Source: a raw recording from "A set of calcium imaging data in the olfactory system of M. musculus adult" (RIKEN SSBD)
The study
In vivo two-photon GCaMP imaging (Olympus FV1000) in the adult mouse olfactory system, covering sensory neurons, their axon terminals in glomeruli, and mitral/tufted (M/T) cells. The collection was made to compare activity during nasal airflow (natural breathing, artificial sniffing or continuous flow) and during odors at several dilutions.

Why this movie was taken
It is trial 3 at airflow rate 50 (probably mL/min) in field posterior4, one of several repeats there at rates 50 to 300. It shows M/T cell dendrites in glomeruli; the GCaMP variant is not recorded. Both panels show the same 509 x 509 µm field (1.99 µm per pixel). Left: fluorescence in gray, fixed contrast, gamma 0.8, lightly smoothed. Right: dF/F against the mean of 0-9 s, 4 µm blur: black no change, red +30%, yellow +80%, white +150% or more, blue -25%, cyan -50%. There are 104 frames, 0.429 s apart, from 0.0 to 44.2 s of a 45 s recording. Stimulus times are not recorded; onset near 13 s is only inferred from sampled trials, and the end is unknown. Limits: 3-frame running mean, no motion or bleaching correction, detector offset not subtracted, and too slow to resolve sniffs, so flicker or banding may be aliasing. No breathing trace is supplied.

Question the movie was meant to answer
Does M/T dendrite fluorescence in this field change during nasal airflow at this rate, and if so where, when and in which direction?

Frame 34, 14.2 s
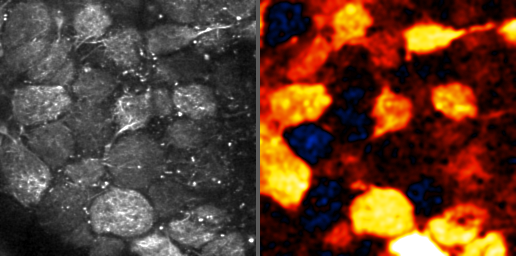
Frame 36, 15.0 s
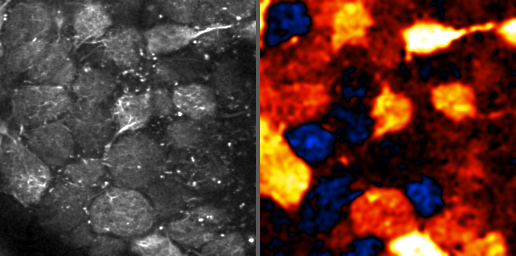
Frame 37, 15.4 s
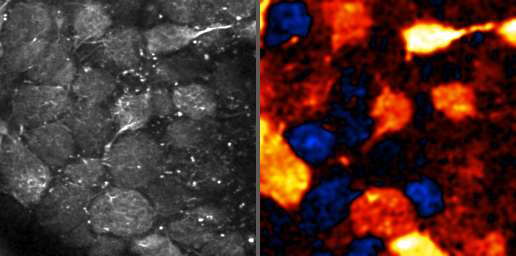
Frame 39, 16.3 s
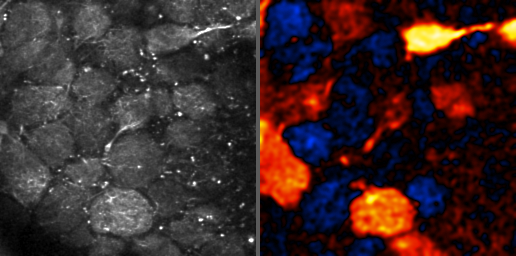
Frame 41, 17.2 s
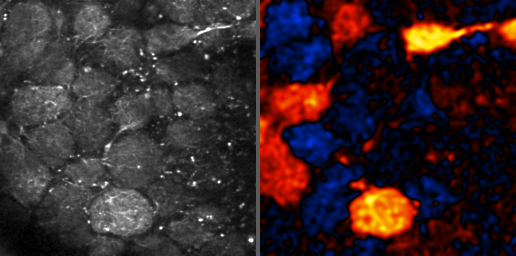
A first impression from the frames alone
Two separated glomeruli fire, dip and fire again during the inferred airflow, with different dip times. Seen: the large lower glomerulus falls from about 100% to 35% at 15.0 s, recovers by 16.3-17.2 s and holds until about 26 s. The broad glomerulus also falls, is weakest near 15.4-16.3 s and brightens again by 17.2 s. The notes treat these as separate stories, and seem to name the broad glomerulus twice (beside the elongated one, and adjoining the opposite-edge one). Their neighbours show a simple peak and decay. The notes say the large glomerulus's dip recurs in the other rate-50 trials. Inference: some glomeruli may have a phasic and a separate tonic drive (for example a pressure transient then steady flow or trace odor) with an inhibitory pause between. The differing dip times argue against one shared missed sniff.

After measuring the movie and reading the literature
Two glomeruli give two-part responses to gentle airflow
In one imaged field of a mouse's smell centre, two separate units flared, dropped for about a second and then glowed again in all four trials where gentle air was probably sent through the nose; the cause is untested, and the effect was weaker in one trial at a higher flow and missing in one at the highest.

The deciding tests are missing: no breathing or flow trace, odor-free control, sensory-terminal match or second high-rate trial. What follows establishes a response shape, not its cause.

Mitral and tufted cell dendrites in a glomerulus reflect what the bulb sends onward. In this field airflow, inferred to start near 13 s, activates many glomeruli. Two well-separated ones peak, fall and rise again to a plateau, in four of four rate-50 trials. In the main movie the large glomerulus goes +131%, +47%, +87%; the broad one +97%, +22%, +58%. Every interior patch does so in the four-trial mean. Twelve of 15 automatic segments never rebound beyond 3 SD at rate 50; the other three overlap these two glomeruli. Segmentation was crude and hand-drawn 'top' reaches 3.1 SD once, so these are the clear cases, not necessarily the only ones.

Could processing have made it? Drift is under half a pixel, the quiet glomerulus shows no dip, and a single decay passed through a three-frame mean cannot rise again. Aliased breathing would have to repeat its phase in four trials and spare neighbours: unlikely, not excluded. The reader's argument from differing dip times is weak, because scan timing cuts the gap to about 0.14 s.

The plateau is weaker in one trial at rate 100 and absent in one at 300, where an onset peak remains. That suggests a fast response plus a slower sustained one. Against this, the large glomerulus's onset peak also shrinks with rate, and at 300 its baseline is brighter and the image matches less well. Lateral alignment is good, so depth or brain state is the concern.

Whether inhibition digs the dip is undecided. After subtracting the scaled 300 response, four of eight glomerulus-trials still fall by 11-21 points, favouring a pause; four are near-monotonic. Deconvolution depends on an unknown indicator. Trace odor, diluted at high flow, could equally supply the plateau. Phase maps do not establish separate dendrites, because a single-phase glomerulus gives the same result.

The record has no paper text; the probable source, Iwata et al. 2017, could not be opened and may plot these traces. The nearest opened paper, PMC8059884, shows adapting, tonic and biphasic glomerular dynamics that vary with odor concentration. What remains is narrow: a repeatable peak-dip-plateau in two glomeruli during airflow recordings, with provisional loss at high flow. I call it a new case of a known kind.

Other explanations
- Active inhibitory pause between excitations (about 50%, may coexist with the best explanation): supported by the 4 of 8 non-monotonic remainders and the fast fall. Against: 'right' and 'top', without a strong rebound, fall as fast or faster than the large glomerulus (0.38-0.49 and 0.21-0.29 of peak at 1.29 s against 0.32-0.42). Deconvolved broad traces go negative only for assumed decay of 0.8 s or more (and the large one only slightly at 1.0 s), and the indicator is unknown.
- Trace odor in the air line as source of the sustained part (about 30%): preference for low flow fits dilution; untested.
- Missed sniff or aliased breathing (about 7%): repeated latency and unaffected neighbours argue against it; no breathing trace, so not excluded. Wiggles in the rate-100 trial (SD 0.08) may be aliasing.
- Motion, focus, saturation, averaging or display artefact of the rate-50 dip (under 3%): drift small, no dip in the quiet glomerulus, averaging simulation negative.
- Different dendrites for the two phases (about 25%): phase maps each repeat well (0.86, 0.96) but match each other weakly in dF/F (0.1-0.4); in raw dF they match better (0.5-0.7), and single-phase 'leftlow' shows as much loss in dF/F (0.06-0.08). Not specific.

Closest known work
Passages were read around search words, not whole papers.
- Nearest, PMC8059884 (opened): odor-evoked glutamate signals on mouse M/T dendrites can adapt, facilitate, be biphasic or tonic, differ between glomeruli and change with concentration. Left as new: in airflow recordings, a peak-dip-plateau in two glomeruli that is weaker at 100 and absent at 300 (one trial each). Its 'biphasic' means excitation plus suppression.
- PMC3027679 (opened): in rats, applied nasal airflow drives respiration-related M/T firing. Differs: simulated sniff cycles and electrophysiology; no sustained second phase in passages read.
- PMC6597857 (opened): clean-air inhalation activates 22/231 superficial tufted and 0/89 mitral cells tested. Differs: single inhalations.
- PMC3610170 (opened): clean-air sniff bursts raise M/T fluorescence in responding and non-responding areas. Differs: follows sniffs in awake mice.
- PMC5890244 (opened): no hits for the words searched; abstract describes temporally diverse odor responses of sister M/T cells.
- PMC8007577, PMC7335155 (opened): background and citation only.
- PMC4585128 (abstract only): M/T habituation after prolonged odor reflects lower sensory input.

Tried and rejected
- Global artefact as cause of the dip: rejected.
- Running-mean artefact: simulated single decays, time constants 0.3-2 s, gave no post-peak rise. This does not test aliasing of breathing.
- Different dip times as evidence against a shared cause: not usable, gap about 0.14 s after scan correction.
- 'No pause needed': downgraded, since 4 of 8 remainders fall by 11-21 points.
- Separate dendritic elements: not specific.
- Oscillation in the plateau: mixed periods (about 2-7 s) and large-broad correlations from -0.63 to 0.75; inconclusive.
- Automatic segmentation: boundaries poor, used only as a census. Segment averages dilute the rebound (broad segments 0-4.9 SD); two dark-corner segments are noisy.
- Unexplained: broad rises to about +64% after 25 s in the 300 trial; 'elongTop' has a 7.6 SD late bump at 300.
- Not done: 200_4, 300_4, sensory-terminal movies; last literature search refused.

